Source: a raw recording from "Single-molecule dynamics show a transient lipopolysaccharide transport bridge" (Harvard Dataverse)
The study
The authors film single dye-labelled subunits (LptA, B, C, D or E) of the machine that carries LPS from the inner to the outer membrane, in bacteria (inferred to be live Escherichia coli), with and without perturbations such as inhibiting LpxC, an enzyme of LPS synthesis.

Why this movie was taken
It is one of several recordings of labelled LptB, the cytoplasmic ATPase of the inner-membrane complex, collected to compare untreated cells with LpxC-inhibited cells. This is an untreated control; no stimulus is recorded. Single-molecule TIRF lights only the side of each cell next to the coverslip. Yellow to white: labelled LptB (tag and dye unknown; subunit inferred from strain numbers). Blue: cell bodies from one inverted phase-contrast still taken about 17 s earlier and repeated in every frame, so it cannot show change and may be offset. 150 frames, 0.10 s apart, 0 to 15.2 s, the start of a 51 s recording. Spot-rich 30.7 µm crop, 0.080 µm per pixel; smoothed, static background subtracted, fixed contrast, no bleach or drift correction. Spots can vanish by bleaching, blinking or leaving the lit zone; some may be dye on the glass.

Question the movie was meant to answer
Where do LptB spots appear in untreated cells, do they move or stay put, and how long does each remain visible?

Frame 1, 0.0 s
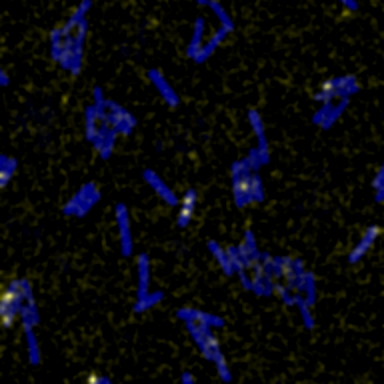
These rod-shaped bacteria, probably live E. coli, must move LPS made at the inner membrane to the cell surface. Earlier work shows that two LptB ATPases sit on the cytoplasmic side of LptF and LptG. ATP hydrolysis there extracts LPS and pushes it through LptC and along a periplasmic bridge of LptA to LptD and LptE in the outer membrane (PMC9972910). Outer-membrane proteins and LPS are practically immobile (PMC11912417), so LptB in a complete bridge should stay nearly still, whereas LptB in an unbridged complex should drift in the membrane and unbound LptB should race through the cytoplasm. Elsewhere, blocking LpxC led to loss of LptA and LptD, so bridges probably need LPS (PMC8727689). This untreated control asks which behaviour occurs, and for how long, when LPS synthesis is not inhibited.

At the start, a few LptB molecules or small groups are visible as compact spots. One short solitary cell holds two about 1 µm apart along its body, the middle and upper-right clusters hold one each, and the lower-left cluster holds two. Many cells show none, probably because few LptB molecules are labelled and lit near the glass. Freely diffusing cytoplasmic protein would smear within a 0.1 s frame, so these compact spots probably mark membrane-bound LptB. Whether they are anchored or drifting cannot be judged from one frame.

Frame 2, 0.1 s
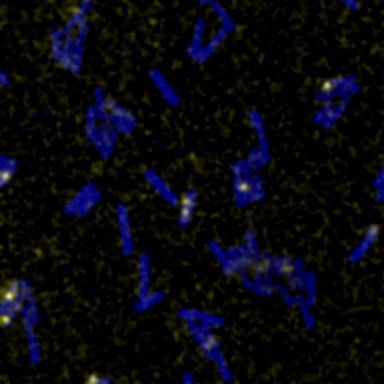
Most of the clear LptB spots stay put over this first 0.1 s, as expected for ATPase held at the inner membrane rather than free in the cytoplasm. The molecule or small group in the middle cluster, the one in the upper-right cluster and the two in the lower-left cluster all reappear within about 0.1 µm of where they were. A cytoplasmic protein would typically cross a micrometre or more in that time.

This does not yet show bridging to the outer membrane. In other work, E. coli inner-membrane proteins or protein domains diffuse at roughly 0.05 to 0.4 µm²/s (PMC4276291), so an LptB₂FGC complex without a bridge would probably move only 0.1 to 0.4 µm per frame, and anchoring has to be judged over many frames. One spot, in a cell at the left edge, shifts by about 0.2 µm, which could be such a step, although the crop edge makes its position uncertain. The pair in the short solitary cell looks dimmer and less sharply separated, which could be slight movement or photon noise. Faint patches in the large cluster are too weak to count as arrivals.

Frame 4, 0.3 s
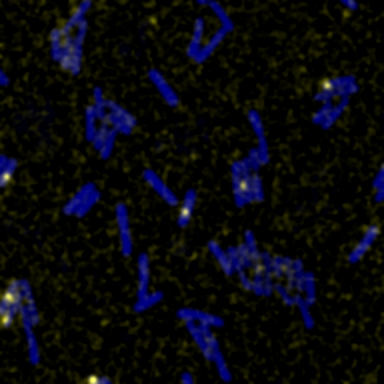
The short solitary cell loses one of its two LptB signals while the other holds its place. The molecule nearer one pole, about 0.6 µm from mid-cell, fades by 0.2 s and is gone by 0.3 s, whereas its partner, about 0.9 µm along the cell and just beyond mid-cell, stays within 0.1 µm and ends as a compact spot. This now supports two separate emitters rather than noise. The loss is probably bleaching, blinking or escape from the lit zone around the cell's curve. Joining its partner is less likely, since that would need a near-micrometre move in 0.2 s, too far for a typical membrane complex. The loss therefore does not show that a bridge came apart.

LptB in the middle, upper-right and lower-left clusters also remains within about 0.1 µm, and the left-edge spot makes no further clear step. Repeated small displacements are beginning to favour confinement, although 0.3 s is too short to establish bridging. The bright spot at the bottom edge sits beside its cell's outline, so glass-bound dye remains possible there.

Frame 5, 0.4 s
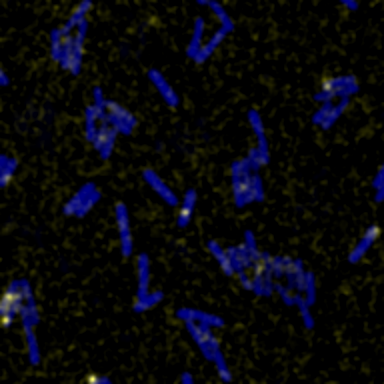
LptB in most marked cells still holds its position, but several signals weaken without travelling. The left-edge spot drops most sharply, and those in the middle and upper-right clusters dim in place, while the one in the short solitary cell and the lower of the lower-left pair stay compact. Uneven losses argue against a simple lamp or focus change. Dye blinking, partial bleaching within a small group or movement away from the glass fits better. Motion during the exposure could also spread the light, so dimming alone does not show release from a bridge.

In the lower-left cluster, the upper LptB signal becomes less peaked and extends sideways by roughly half a micrometre. This may be a drifting, unbridged complex or a second emitter beside a stationary one; one frame cannot separate them. Faint signal at the pole of the solitary cell near the right edge strengthens slightly, but is not yet a clear arrival.

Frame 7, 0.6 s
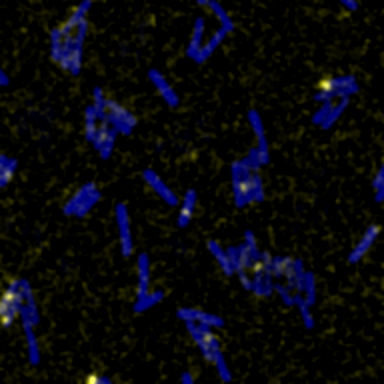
LptB in the middle and upper-right clusters regains brightness almost where it had dimmed, within about 0.05 and 0.15 µm respectively. Irreversible bleaching therefore cannot explain that earlier dimming. Dye blinking, a small change in height within the lit zone or photon noise probably can, and the ATPase itself need not have left its site. In the lower-left cluster, the upper LptB signal is compact again by 0.5 s at its old position. This weakens the earlier suggestion of a drifting complex, although a second, briefly visible emitter remains possible.

A faint signal in the large cluster sharpens at 0.5 s and persists at 0.6 s, while LptB in the cluster below it becomes clearer only at 0.6 s. Neither is yet a secure arrival. The polar signal in the solitary cell near the right edge fades again. Repeated return to the same sites favours confined LptB, but does not show that a bridge holds it.

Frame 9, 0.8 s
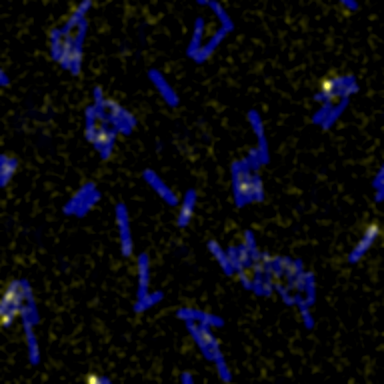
LptB is showing two behaviours: sites that keep their place and signals too brief to follow. In the middle and upper-right clusters, LptB stays within about 0.1 µm, now over 0.8 s despite the dimming. Unbridged membrane complexes would probably have wandered several tenths of a micrometre by now, so tethering, perhaps by a bridge, gains support. Glass-bound dye would also stay still, and another inner-membrane protein, TonB, is confined to patches of about 0.27 µm radius without a permanent link to the outer membrane (PMC5147803). The left-edge LptB behaves differently: it shifts by roughly half a micrometre between 0.5 and 0.8 s as it weakens, as a drifting complex might.

In the large cluster, the earlier faint signal is gone by 0.7 s. Another appears about 2 µm away and is lost by 0.8 s. A membrane complex could not plausibly make that jump, so these are probably separate emitters, blinks or noise. In the upper-left cluster of interlocked cells, LptB, faintly detectable since 0.4 s, becomes distinct at one site, a more credible appearance.

LptB signal at the pole of the right-hand solitary cell recovers and stretches along the cell by 0.8 s, suggesting local drift or several molecules. The lone spot in the short solitary cell brightens, then dims nearly in place.

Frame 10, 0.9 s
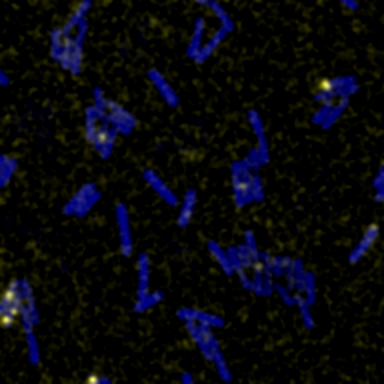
LptB gains a third clear signal in the lower-left cluster while the two established ones there hold their sites. The newcomer lies about 0.9 µm from the lower spot and 1.3 µm from the upper. With both still present, it is best read as another emitter, perhaps a dye leaving a dark state or a complex entering the lit zone, rather than a known molecule that jumped. One frame cannot show that a new transporter assembled.

LptB in the upper-right, middle and upper-left interlocked clusters again stays within about 0.1 µm, even as the middle one dims and spreads slightly. This extends the case for confinement, though dye on the glass is still possible for the upper-right spot at its cluster's margin.

At the right-hand solitary cell's pole, LptB loses its extension along the cell, weakening the case for drift. The short solitary cell's spot dims further in place, and a compact signal in the large cluster is too new to trust.

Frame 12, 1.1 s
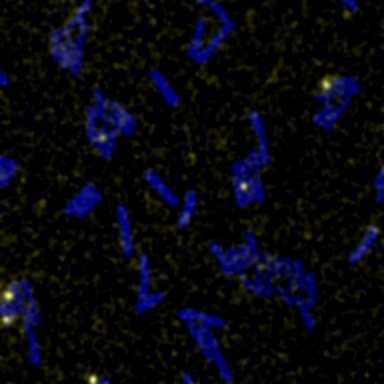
One LptB signal in the lower-left cluster now behaves as an unbridged complex might, while its neighbours stay fixed. The newcomer lasts only two frames. By 1.0 s it lies about 0.3 µm nearer the lower spot, and by 1.1 s it is gone. A freely drifting inner-membrane complex could make such a step, but one displacement beside a bright neighbour is weak evidence, and two separate blinks are possible. The lower spot dims slightly rather than brightening, so the two molecules did not obviously merge. Bleaching, blinking or leaving the lit zone could each explain the loss.

LptB in the middle cluster brightens sharply within about 0.1 µm of its old site, so its dimming and spreading at 0.9 s were not the start of movement. The upper-right and interlocked-cluster spots also hold position as they weaken. After 1.1 s, the longer-lived sites still favour tethering, whereas the large-cluster signal seen at 0.9 s has already vanished.

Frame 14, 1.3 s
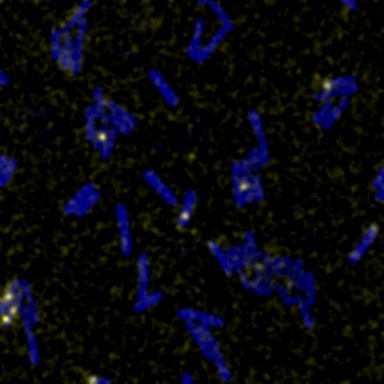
LptB in the lower-left cluster now looks more like an intermittently visible molecule at a preferred site than a drifting complex. After vanishing at 1.1 s, a third signal returns at 1.2 s and stays through 1.3 s, moving only 0.1 to 0.2 µm. It lies roughly 0.9 µm from the lower spot, close to where the newcomer appeared at 0.9 s. This weakens the earlier reading of its 0.3 µm step as free diffusion. Dye blinking at a confined site probably explains the gap, although another complex entering the lit zone is not excluded.

The short solitary cell shows the same pattern: its LptB nearly disappears at 1.2 s, then recovers sharply by 1.3 s near the weak signal of 1.1 s, so that loss was not permanent bleaching. LptB in the interlocked cluster brightens in place, while the middle and upper-right signals weaken without clear travel. Visibility therefore underestimates how long LptB remains at a site, and fading is not evidence that a bridge has released it.

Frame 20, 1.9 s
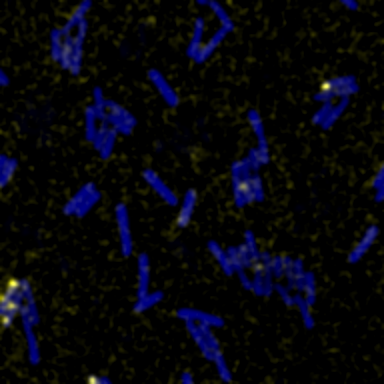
LptB in the interlocked cluster reaches the end of its visible run, fading at its site by 1.6 s and staying dark through 1.9 s, about 1 s after it became distinct. No travel precedes the loss. Bleaching, a long dark state or leaving the lit zone all fit, so that second is a minimum binding time, not a measured bridge lifetime.

The lower-left cluster gains LptB signal about 1 µm from its established upper site. It brightens at 1.5 s, disappears at 1.7 s and returns by 1.9 s within about 0.2 µm, probably one blinking, confined emitter. From 1.6 s the upper signal lies several tenths of a micrometre away, beside the crop edge. Drift of an unbridged complex or exchange between two emitters could explain this, so its earlier description as fixed no longer holds securely.

LptB in the middle and upper-right clusters keeps its sites for almost 2 s despite fluctuations. That favours tethering, although glass-bound dye is still possible for the upper-right one.

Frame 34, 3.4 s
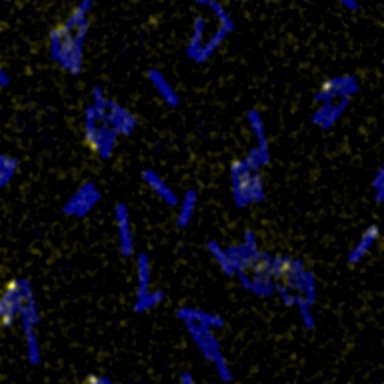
LptB keeps returning to the same few sites across this longer 1.5 s interval while several new ones light up. In the upper-right cluster it dips at 2.4 s to roughly 60% of its usual brightness without going dark, and stays within about 0.1 µm. The middle cluster's site, held since the start, brightens at 2.7 s and blinks for a frame. An unbridged complex would probably have wandered more over 3.4 s, so bridging fits, but only by inference.

In the lower-left cluster, the topmost LptB dims and wobbles by up to half a micrometre, yet ends within 0.2 µm of its start, and the lower signal persists. Signals between them smear and weaken, through drift, overlapping emitters or bleaching.

The short solitary cell is dark from about 2.0 s, probably by bleaching or a long dark state. LptB appears at 2.9 s in the elongated cluster neighbouring the interlocked one and keeps that site to 3.4 s. It also returns to the right-hand solitary cell's pole from about 3.1 s. From 3.3 to 3.4 s, signals arise in the large cluster, at the upper corner of the middle cluster, and in the interlocked cluster about 1 µm from its earlier site; these are too brief to call binding.

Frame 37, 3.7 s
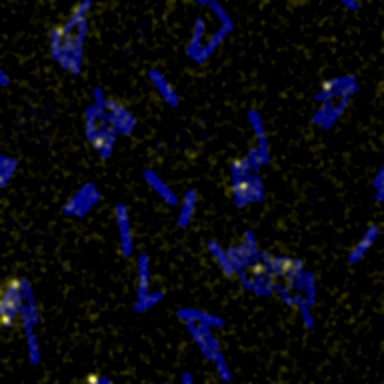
LptB in the interlocked cluster behaves more like a drifting membrane complex than the neighbouring confined ones do. Its signal, new at 3.4 s, is compact and bright at 3.5 and 3.6 s, then dims at 3.7 s. Each frame shifts it by roughly 0.1 to 0.4 µm, leaving it about half a micrometre away, nearer the site that was active in this cluster before 1.6 s. An unbridged LptB₂FG or LptB₂FGC complex could travel this far, and much faster cytoplasmic LptB would blur. Overlapping emitters at the elongated start could exaggerate the first step.

Elsewhere LptB stays within about 0.2 µm: two sites in the large cluster, the upper-right site, the elongated cluster's site, and two in the middle cluster. The lower middle-cluster signal is the one held since 0.0 s, now brighter; the upper one, new at 3.3 s, has persisted but is weaker. Tethering is plausible, perhaps by a bridge.

In the lower-left cluster, the topmost LptB creeps about 0.3 µm while the lower one holds. LptB at the right-hand solitary cell's pole is lost by 3.5 s, by bleaching, blinking or departure.

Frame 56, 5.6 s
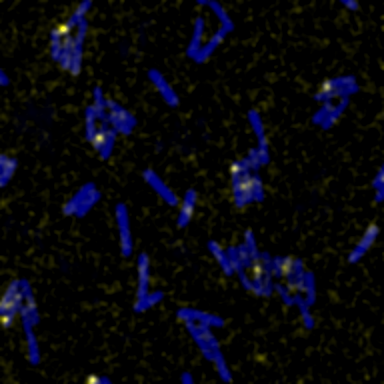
LptB molecules now separate more clearly into confined and wandering ones. In the elongated cluster, LptB held within about 0.15 µm since 2.9 s roughly doubles in brightness at 5.2 s and shifts about 0.3 µm in its last frames, becoming the brightest signal among the cells by 5.6 s.

In the short solitary cell, dark at 3.7 s, a signal appears near one pole at about 4.0 s and lies about 0.9 µm away, toward mid-cell, by 5.6 s. It takes irregular steps, some backward. An unbridged complex diffusing in the inner membrane fits, though a second signal that flashes near the other pole at 4.9 s shows more than one emitter, so handover could mimic the walk.

Elsewhere, the lower middle-cluster LptB, the upper-right and lower-left sites and both large-cluster sites persist for 1.9 s within about 0.2 µm, as bridging predicts. A still, off-cell spot also appears at 4.1 s, so immobility alone cannot prove bridging.

The upper middle-cluster signal dims for a frame at 4.0 s and settles by 4.6 s about 0.45 µm away, perhaps a relocated or different molecule. In the interlocked cluster LptB is mostly dark until 5.1 s, then returns beside its site from the first 1.6 s, favouring a reused place over free drift. The topmost lower-left signal fades by 3.9 s; bleaching or departure could explain this.

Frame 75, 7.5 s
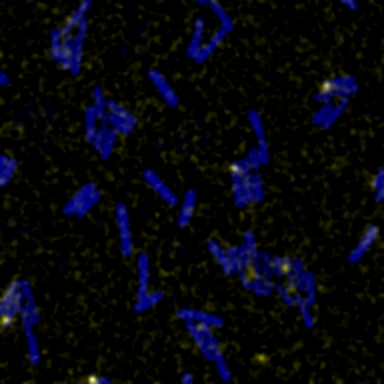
LptB sites separate further into lasting and short-lived ones. In the middle cluster, the lower site, lit since 0.0 s, about doubles in brightness and often looks elongated from 5.7 s. At 6.4 s it splits into two signals about 0.8 µm apart, and both are gone by 6.6 s. The brightening was therefore probably a second LptB arriving or lighting up beside the first, and one of them may have drifted. The stay of about 6.5 s is a minimum, not a bridge lifetime. LptB in the elongated cluster vanishes within one frame at 5.7 s, after about 2.8 s at its site. The middle cluster's upper site, the upper-right one, the right-hand large-cluster site and the lower-left one persist within about 0.2 µm, as tethering predicts. In the interlocked cluster only weak signal remains near 6.0 s.

In the large cluster, an LptB signal brightens at 6.9 s about 1 µm from the right-hand lasting site, shifts about 0.3 µm, then fades by 7.5 s: possible drift. The short solitary cell's signal flickers back at its 5.6 s site, so the wandering-molecule reading weakens in favour of handover or late confinement. The off-cell spot abruptly doubles in brightness at 7.2 s without moving, so a brightness jump alone can reflect dye.

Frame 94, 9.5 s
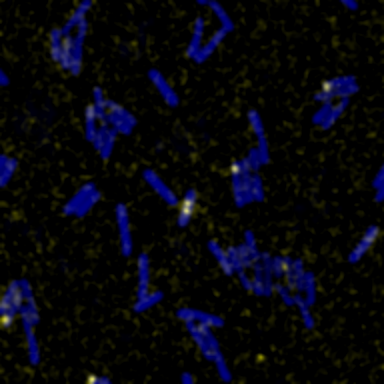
LptB in the short solitary cell now occupies two sites at once. The site near mid-cell, active at 5.6 and 6.4 s, brightens from 8.2 s and holds within about 0.1 µm to 9.5 s. A second signal joins at 8.8 s about 0.8 µm toward one pole, then settles roughly 0.6 µm from the first. The pair lies close to the places its two signals held at the start. Two coexisting emitters strengthen handover over the single-wanderer reading. The steady one fits tethering, while the other's shift could be brief drift before capture or yet another dye; either could have left a dark state or entered the lit zone.

In the large cluster, the left-hand signal, nearly static earlier, drifts from 7.6 s and lies about 0.5 µm farther along by 8.9 s before it is lost by 9.2 s: slow or confined movement, with its host cell uncertain because it borders a gap. LptB at the right-hand solitary cell's pole is lit intermittently from 7.9 s, flares at 8.9 s, then shifts about 0.5 µm along the cell by 9.5 s, a better case for membrane drift. LptB also recurs in the cluster below the large one. The upper middle-cluster, upper-right and lower-left sites hold, extending the case for anchoring but not proving a bridge.

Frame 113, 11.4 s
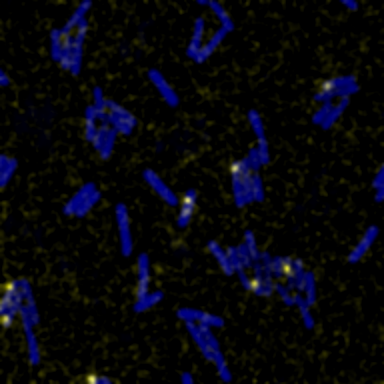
LptB in the short solitary cell now reverses the roles I gave its two molecules. The mid-cell signal I called steady lies about 0.3 µm nearer the far pole at 9.8 s, hovers there to 10.8 s, then returns near its old position as it dims. Its partner stays within about 0.1 µm until a possible 0.2 µm shift at 11.4 s. Both have lasted 2 s or more without roaming the cell, so loose confinement fits better than free diffusion, although close, blinking emitters could mimic the wobble.

The upper middle-cluster LptB reaches nearly 7 s at one site, and the upper-right and lower-left sites have held since the first frame, as tethering predicts. The right-hand large-cluster LptB brightens by about half from 10.1 s and sits about 0.2 µm from its former place, so a second emitter may have joined or replaced it. In the lower-left cluster, an edge signal appears by 10.1 s and is lost by 11.1 s. A signal at 11.4 s lies about 1.5 µm away, so it is probably another emitter. A weak large-cluster signal returns about 0.3 µm from where the drifting one was lost. The off-cell spot, continuously lit since 4.1 s, disappears at 11.0 s in one frame without moving, again showing that loss need not mean release.

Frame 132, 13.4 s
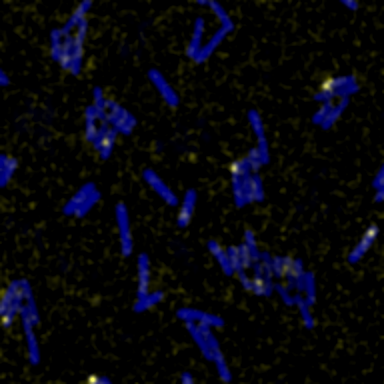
LptB in the short solitary cell loses its two-site arrangement. The two signals, about 0.5 µm apart at 11.9 s, converge into one bright spot between their former places by 12.5 s, with the cell's total signal largely preserved at first, so both molecules are probably overlapping. From 13.0 to 13.4 s the signal runs about 0.7 µm toward the far pole as it fades. That speed suits a free inner-membrane complex, and so release after confinement, although bleaching of one dye and lighting of another could mimic it.

LptB at the right-hand large-cluster site ends a stay of about 9 s: still bright at 12.1 s, it is dark from 12.4 s with no gradual travel away. A second signal about 1 µm off disappears with it. Bleaching, a long dark state or exit from the lit zone could account for either, so neither loss times a bridge's disassembly. The other large-cluster signal fluctuates but recurs within about 0.3 µm for 2 s, making confinement credible.

In the interlocked cluster, bright LptB appears at 11.9 s close to its earlier sites, shifts about 0.4 µm and fades by 12.8 s; one then holds roughly 0.6 µm farther on. Drift of an unbridged complex before capture would fit, but so would two emitters. LptB recurs at the right-hand solitary cell's pole, while the upper middle-cluster site nears 9 s.

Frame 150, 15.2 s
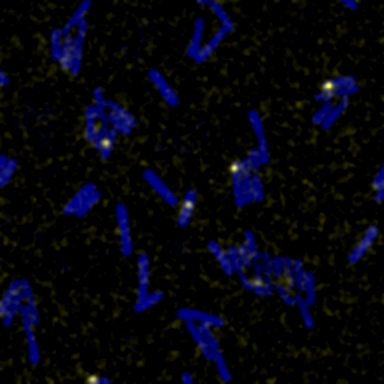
LptB in the lower-left cluster ends the second-longest stay seen in these cells: its lower signal, at one site since 0.0 s, vanishes within a frame at 14.5 s without travel. Such an abrupt end suits bleaching or entry into a dark state better than a bridge letting go, so more than 14 s is a minimum for its anchoring.

LptB at the upper middle-cluster site stays bright within about 0.1 µm, now more than 10 s after settling. That is the stay expected if a complete bridge ties the motor to the outer membrane, though the equally still spot beside the bottom-edge cell shows that glass-bound dye could do the same. LptB in the upper-right cluster is joined from 13.7 to 13.9 s by a second signal about half a micrometre away, dims from 14.0 s, then brightens at its old site by 15.2 s.

In the interlocked cluster, a second LptB signal coexists with the steady one from 13.4 to about 14.3 s, over 1 µm away, and another flashes at 15.0 s near the 11.9 s site. This makes two emitters likelier than the drift and capture suggested at 13.4 s.

The right-hand solitary cell's LptB shifts nearly half a micrometre from its pole, hovers, then fades by 15.2 s. This could be brief drift or handover. The short solitary cell's near-pole signal flickers out, and one appears near mid-cell only at 15.2 s.

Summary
Earlier work shows that LptB powers LPS extraction at the inner membrane, and that a complete bridge of LptC, LptA and LptD/E ties that motor to the nearly immobile outer membrane (PMC11912417). Bridged LptB should therefore stay still, while unbridged complexes should wander. Here, labelled LptB appears as sparse spots in a minority of cells. Most clear spots held their place over the first 0.8 s, while others flickered. The upper-right cluster's LptB stayed at one site from 0 to 15.2 s without going dark. The lower-left cluster's lower LptB stayed from 0 until an abrupt loss at 14.5 s. A middle-cluster site, settled by 4.6 s, lasted more than 10 s to the end. One large-cluster signal lasted about 9 s before going dark by 12.4 s, the lower middle-cluster site lasted about 6.5 s from the start, and many others lasted about 1 to 3 s. LptB in the short solitary cell went dark, returned, occupied two sites from 8.8 s, then converged to one spot by 12.5 s and ran toward a pole. Appearances and losses left the untreated population without an evident overall shift.

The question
This movie answers partly. LptB spots appear along cell bodies, at some poles and at cluster margins, in no fixed pattern. Many of the clear ones stay within about 0.1 to 0.2 µm while visible, and the stillest (upper-right and lower-left sites) scatter by only about 0.05 µm, as little as dye off the cells. A few shift by about half a micrometre or more (interlocked cluster, 3.4 to 3.7 s; left-hand large-cluster signal, 6 to 8.9 s; right-hand solitary cell, 8.9 to 9.5 s; short solitary cell, 4.0 to 5.6 and 13.0 to 13.4 s), and handover between emitters could explain these. Visible stays run from one or two frames to the whole 15.2 s. Stillness fits bridging but does not prove it, because off-cell dye is equally still and other inner-membrane proteins can be confined without a bridge (TonB, PMC5147803). Blinking and bleaching mean these times are not bridge lifetimes. The effect of LpxC inhibition cannot be judged here, although elsewhere it led to loss of LptA and LptD (PMC8727689).

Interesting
1. LptB reappears at earlier sites: near mid-cell in the short solitary cell (0.0, 5.6, 6.4 and 8.2 to 9.5 s) and in the interlocked cluster (0.4 to 1.6, 5.1 to 5.6, 11.9 to 12.6 and 15.0 s). This could be one blinking molecule or a transporter site reused by exchange. The off-cell spot stayed lit for about 7 s and then vanished, so long dark states are not demonstrated here; confidence is low either way. Two-colour sparse labelling, with fixed cells to measure dye blinking, would separate them.

2. The three longest-lived LptB sites assigned to cells lie at or near cluster margins, as does the still spot beside the bottom-edge cell. They could be bridged transporters, glass-bound dye or overlay offset. Only one bright off-cell spot persisted although cells fill about a fifth of the field, which argues against glass dye for most sites, but another untreated recording has many off-cell spots. Confidence in any biological preference is low. Imaging a simultaneous membrane marker, unlabelled-strain controls and LptB unable to bind LptF/G would test it.

3. LptB signal is uneven between cells: the short solitary cell is repeatedly active, while several other solitary cells show no clear spot. This probably reflects sparse labelling, though expression or cell-cycle state could contribute. Confidence is low with so few cells. Measuring total LptB alongside spot number and cell length in many cells would tell.

